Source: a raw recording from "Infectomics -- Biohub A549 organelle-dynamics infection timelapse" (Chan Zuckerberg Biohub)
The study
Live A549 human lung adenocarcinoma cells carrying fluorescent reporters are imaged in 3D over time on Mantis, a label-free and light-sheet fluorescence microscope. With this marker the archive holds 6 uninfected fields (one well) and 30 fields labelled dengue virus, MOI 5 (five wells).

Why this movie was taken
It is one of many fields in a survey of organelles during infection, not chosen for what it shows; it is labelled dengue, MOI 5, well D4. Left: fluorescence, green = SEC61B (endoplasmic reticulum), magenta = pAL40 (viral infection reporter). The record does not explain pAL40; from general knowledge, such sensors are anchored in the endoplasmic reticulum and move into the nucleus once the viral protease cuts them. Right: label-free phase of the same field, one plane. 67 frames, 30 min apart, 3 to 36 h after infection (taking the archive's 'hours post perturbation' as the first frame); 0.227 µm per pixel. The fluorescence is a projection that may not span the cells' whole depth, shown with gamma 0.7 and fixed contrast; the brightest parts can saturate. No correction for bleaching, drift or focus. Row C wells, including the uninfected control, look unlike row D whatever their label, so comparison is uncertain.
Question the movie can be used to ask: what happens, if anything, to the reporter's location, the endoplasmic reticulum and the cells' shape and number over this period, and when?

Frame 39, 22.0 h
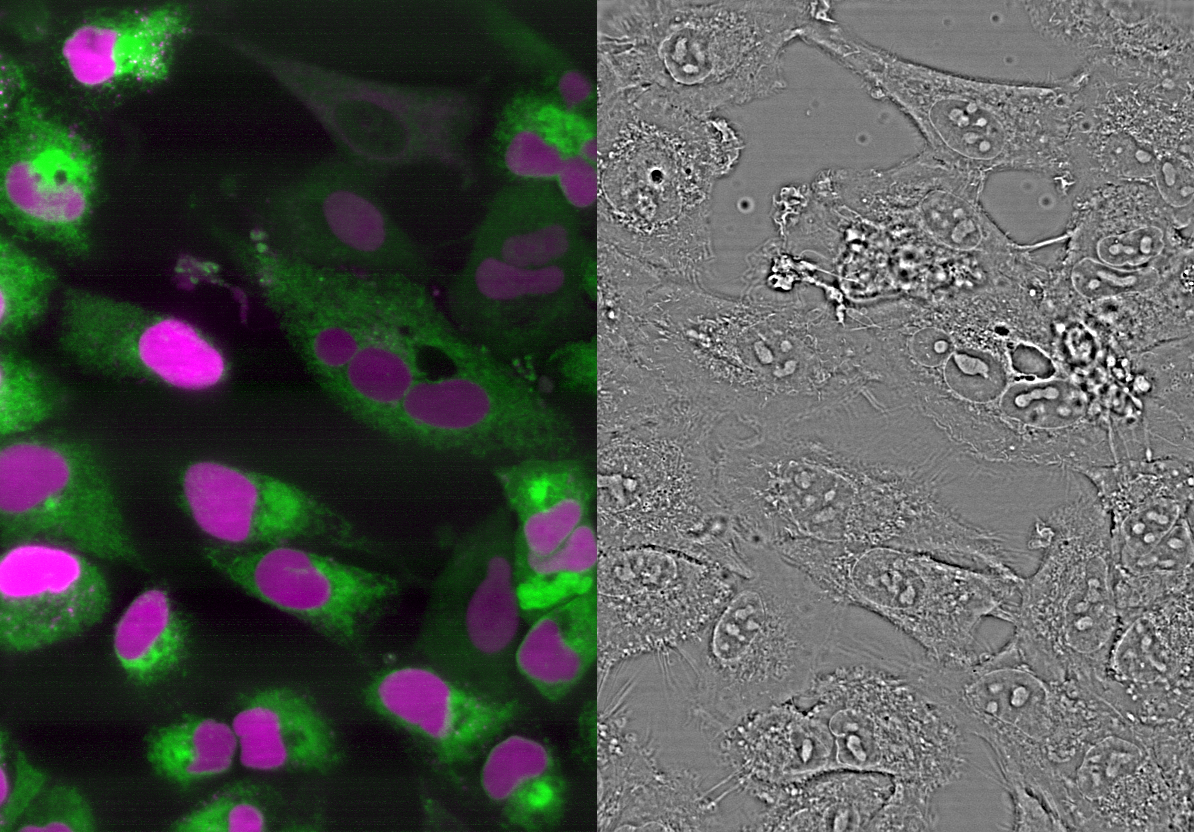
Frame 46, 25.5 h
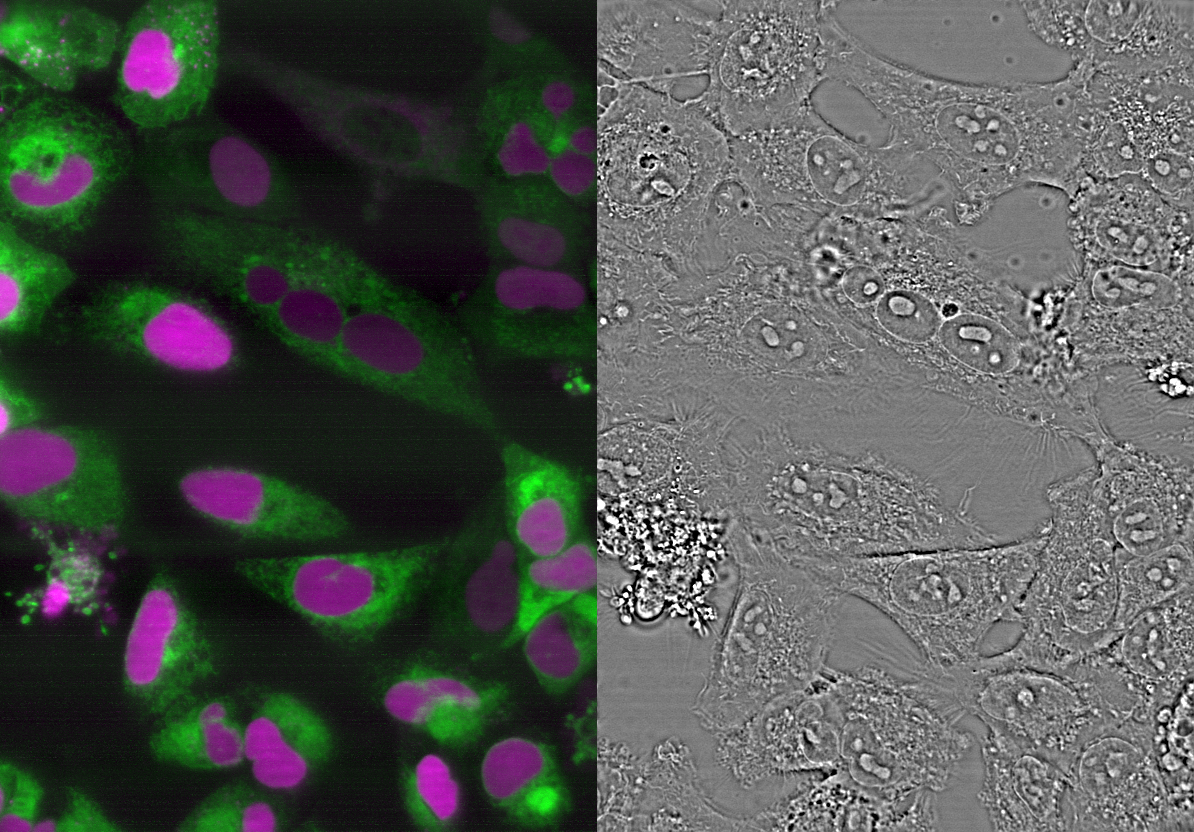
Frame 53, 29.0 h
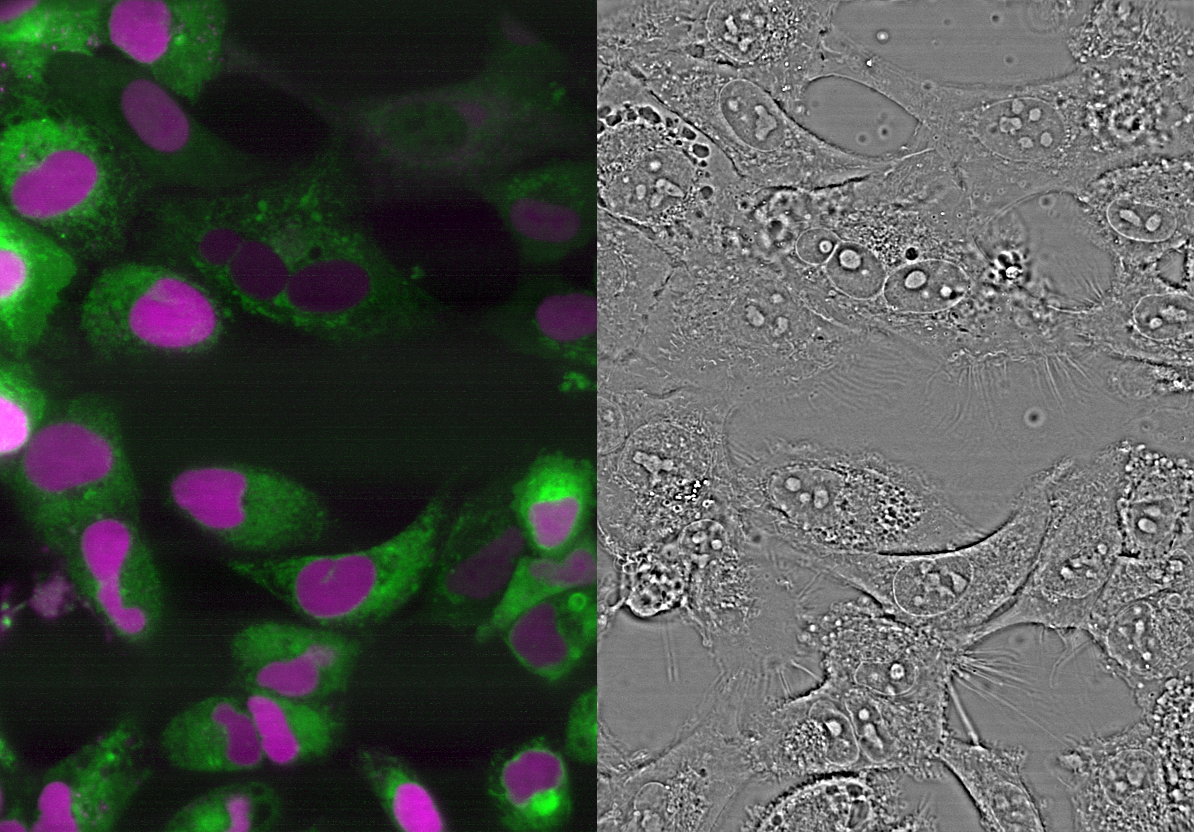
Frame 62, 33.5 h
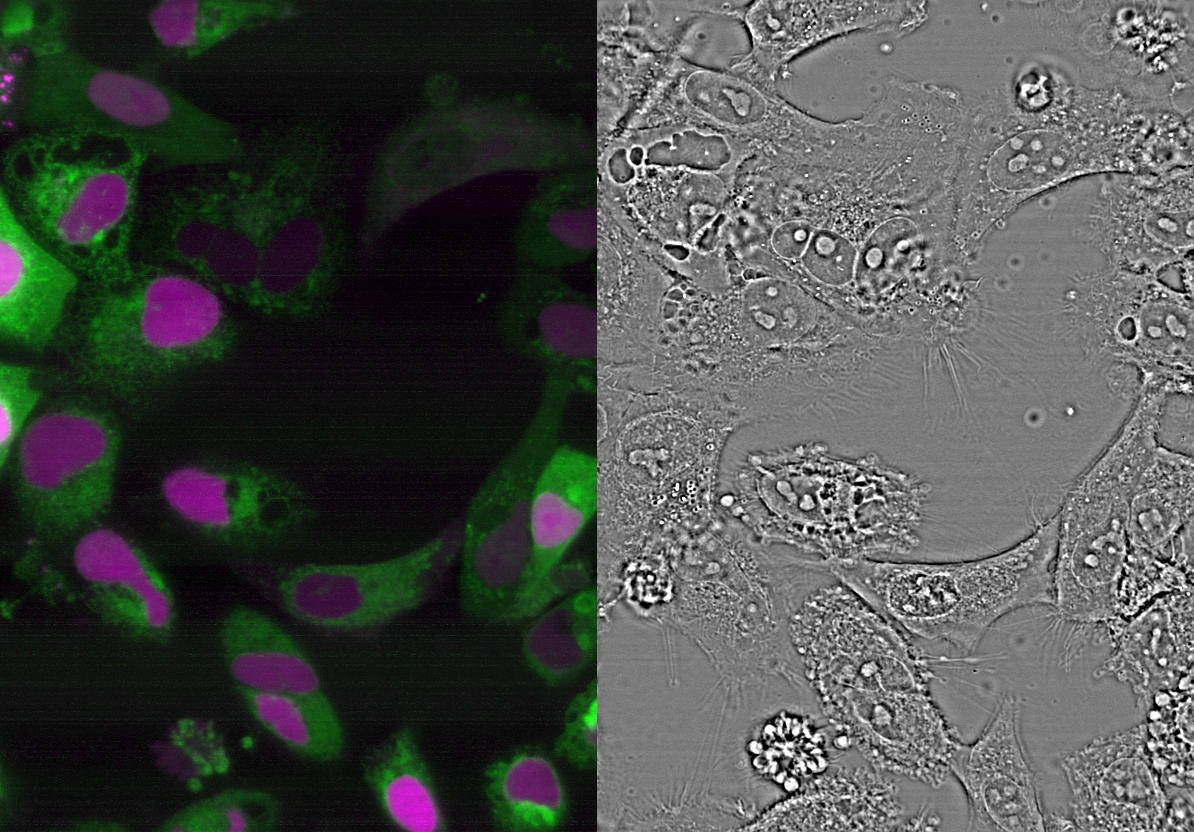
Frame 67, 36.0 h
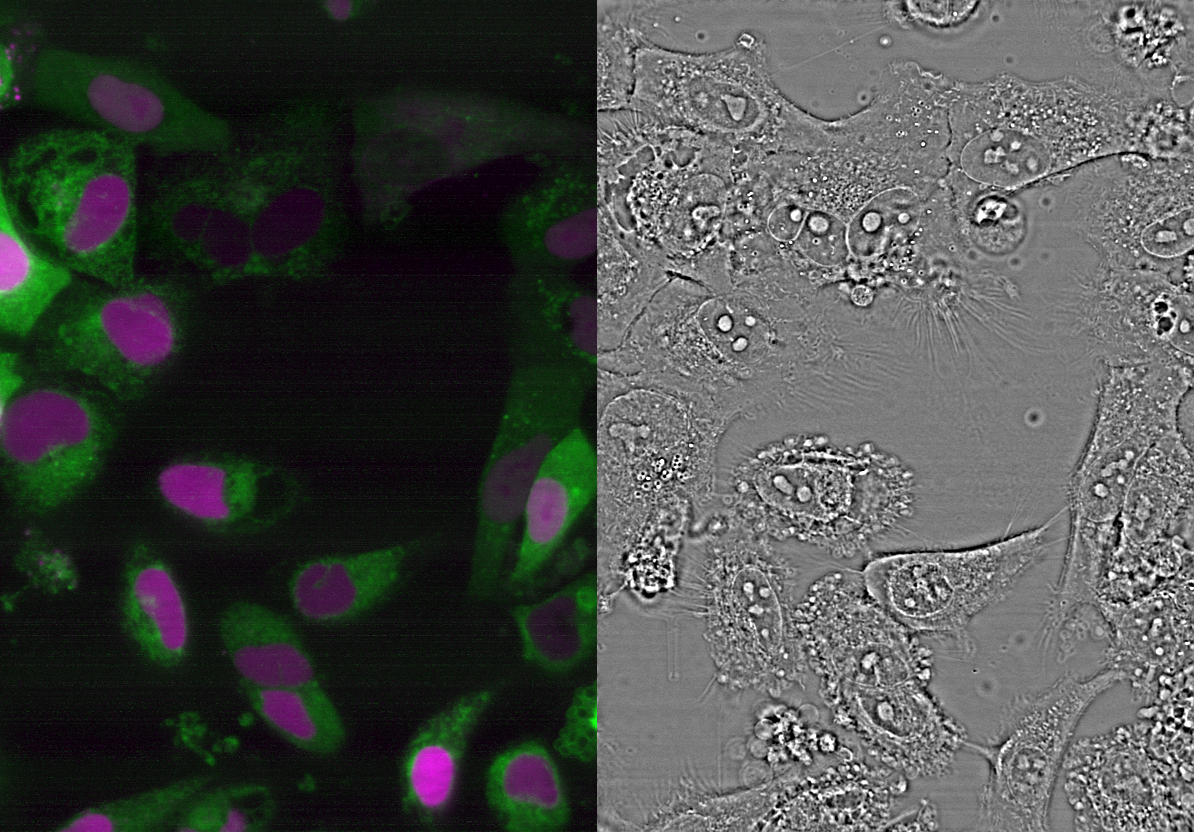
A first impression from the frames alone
A dense juxtanuclear ER patch persists for many hours and is spared when the rest of the ER fills with holes. Frames: this cell has a compact SEC61B patch against a flat or indented nuclear face from about 12-13 h. The patch disperses somewhat by 28-29 h. From 30 h the peripheral ER breaks into strands around cavities that merge into one main hole by about 35 h, while a dense SEC61B block stays against the nucleus. Inference: two ER domains may differ physically, one that swells or is pushed aside and one that resists. Dengue is known to build clustered ER membranes near the nucleus, so the resistant block could be a replication zone. A centrosome-Golgi region packed with ER would look the same.

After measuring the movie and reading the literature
Dense ER beside the nucleus outlasts late vacuoles
In 5 vacuole-filled cells noticed in 2 of 6 movies, endoplasmic reticulum close to the nucleus outlasted that of the outer cytoplasm, clearly in 3 and mildly in 2 (measured in one); that cell's mother already had such a dense patch by 5.5 h, and whether the patch is a viral factory or the cell's normal centre was not tested.

The tests that would identify the patch could not be run: there is no centrosome, Golgi, viral or luminal-ER marker, no electron microscopy, and no sound uninfected control. What follows is morphology, measured in one cell and seen in five.

Phase vacuoles appear in the marked cell at 28.5-29 h, ring it by 30-32 h and merge into one main cavity by 35-36 h. From 29 to 36 h SEC61B near the nucleus falls 26% and in the periphery 72%; their ratio rises from 1.8 to 4.9. Bleaching alone would not raise it, and separate phase images show the holes. A projection that overlays thick near-nuclear ER on vacuoles could exaggerate the contrast.

"Spared" is too strong. The dense region shrinks from 153 to about 54-66 µm2, small holes appear beside and inside it, and in the last frames the phase-dark fraction is higher near the nucleus than outside, partly because the large cavity has a grey interior. Nor was the patch steady: it was strongest at 12 h and weak by 28-29 h.

Five foamy cells were noticed, three here and two in D3. Near-nuclear ER clearly outlasts the periphery in three and mildly in two. One mild cell seems to lose its foam again, in a single phase plane. No foam was noticed in D2, C2, C3 or C4, one movie each, although one D2 cell holds isolated ER-free holes. Two of six movies is too few, with unlike controls, to tie this to infection. A per-cell patch index did not separate wells.

The patch is older than 12-13 h. The cell is a daughter of a division at 10-10.5 h; its mother had a dense ER mass at a nuclear dent by 5.5-8.5 h, and the daughter had one by 11 h. This is one lineage, followed by eye, already exposed to virus. Published flavivirus replication compartments rise from 16 h (PMC10754076), so early presence favours an ordinary cytocentre, as does the ER-poor core in two of the three clear cells. But the measured cell shows no obvious ring, and a viral compartment could later occupy the same site. I put the cytocentre at about 55% and the viral compartment at 30%.

The vacuoles' origin is also untested: SEC61B around them does not exceed shifted controls. Zika is reported to cause ER-derived vacuoles (review PMC6971992).

What remains is a modest addition: near-nuclear ER outlasts peripheral ER during foaming in these five cells, and in one lineage the patch came before. Staining foamy cells for gamma-tubulin, Golgi, dsRNA and an ER-lumen marker would decide.

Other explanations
(a) Viral main replication compartment or convoluted membrane, about 30%. For: DENV concentrates ER in this place (PMC10754076); foam was noticed only in two dengue-labelled row D wells. Against: patch by 5.5 h, well before the published rise from 16 h, and weakening to 29 h. A viral compartment could form at the cytocentre later; the images cannot separate this. Reporter timing is not strong evidence: it was read by eye, dim nuclear signal is visible from 3 h, and the mother's was not measured. (b) ER sheets resisting dilation better than tubules, independent of virus: about 10%, overlaps the preferred reading. (c) Vacuole origin (dilated ER or endosome/macropinosome): open. SEC61B just outside the vacuoles in the measured cell (22-28) exceeds inside (about 15-20) but not the position-shifted control (22-27), so no wall enrichment is shown. (d) Projection/focus: about 5%. The projection may omit depth and overlay thick near-nuclear ER over vacuoles, so it could exaggerate the sparing; it is unlikely to create the holes, which match in separate one-plane phase. (e) Bleaching alone: does not raise the ratio. Averaging and frame selection: not used for the single-cell series.

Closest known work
Nearest opened: PMC10754076 (passages): flaviviruses including DENV concentrate ER in perinuclear main replication compartments of 50-300 µm2, rising from 16 hpi. Same: dense perinuclear ER; late size here (54-155 µm2) fits. Differs: patch seen by 5.5 h, no viral marker, no vacuoles in the passages read. PMC6971992 (review, passages): reports that Zika causes extensive ER-derived vacuoles and paraptosis-like death (citing Monel 2017, not opened). Differs: Zika; no spared patch in the passages read. PMC9640912 (passages): DENV protease/ER reporter in U2OS, nuclear signal from about 8 h and rising perinuclear ER. PMC13678465, PMC11546839: search abstracts only. Left as new: only that near-nuclear ER outlasts peripheral ER during foaming, in 5 cells, and that in one lineage the patch preceded it by a cell division.

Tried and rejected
Patch index (97th/50th percentile of SEC61B per cell): medians 1.5-3.5 in all wells, 2-16 cells per frame, rough segmentation, no separation between wells; so infection-specificity of the patch is not supported. Vacuole-wall enrichment: not shown. Phase-dark blob count, frame 1 -> 67: D4 14 -> 128, D3 21 -> 138, D2 32 -> 48, C2 20 -> 30, C3 23 -> 36, C4 22 -> 34; not normalised to cell number, counts debris, and in D4 had already reached 77 at frame 40, before this cell foamed, so it is only rough support. Reporter puncta beside the nucleus fade after frame 19 and are nearly gone by 53; this says nothing of viral antigen. No near-duplicate frames. Automatic track invalid before frame 19.

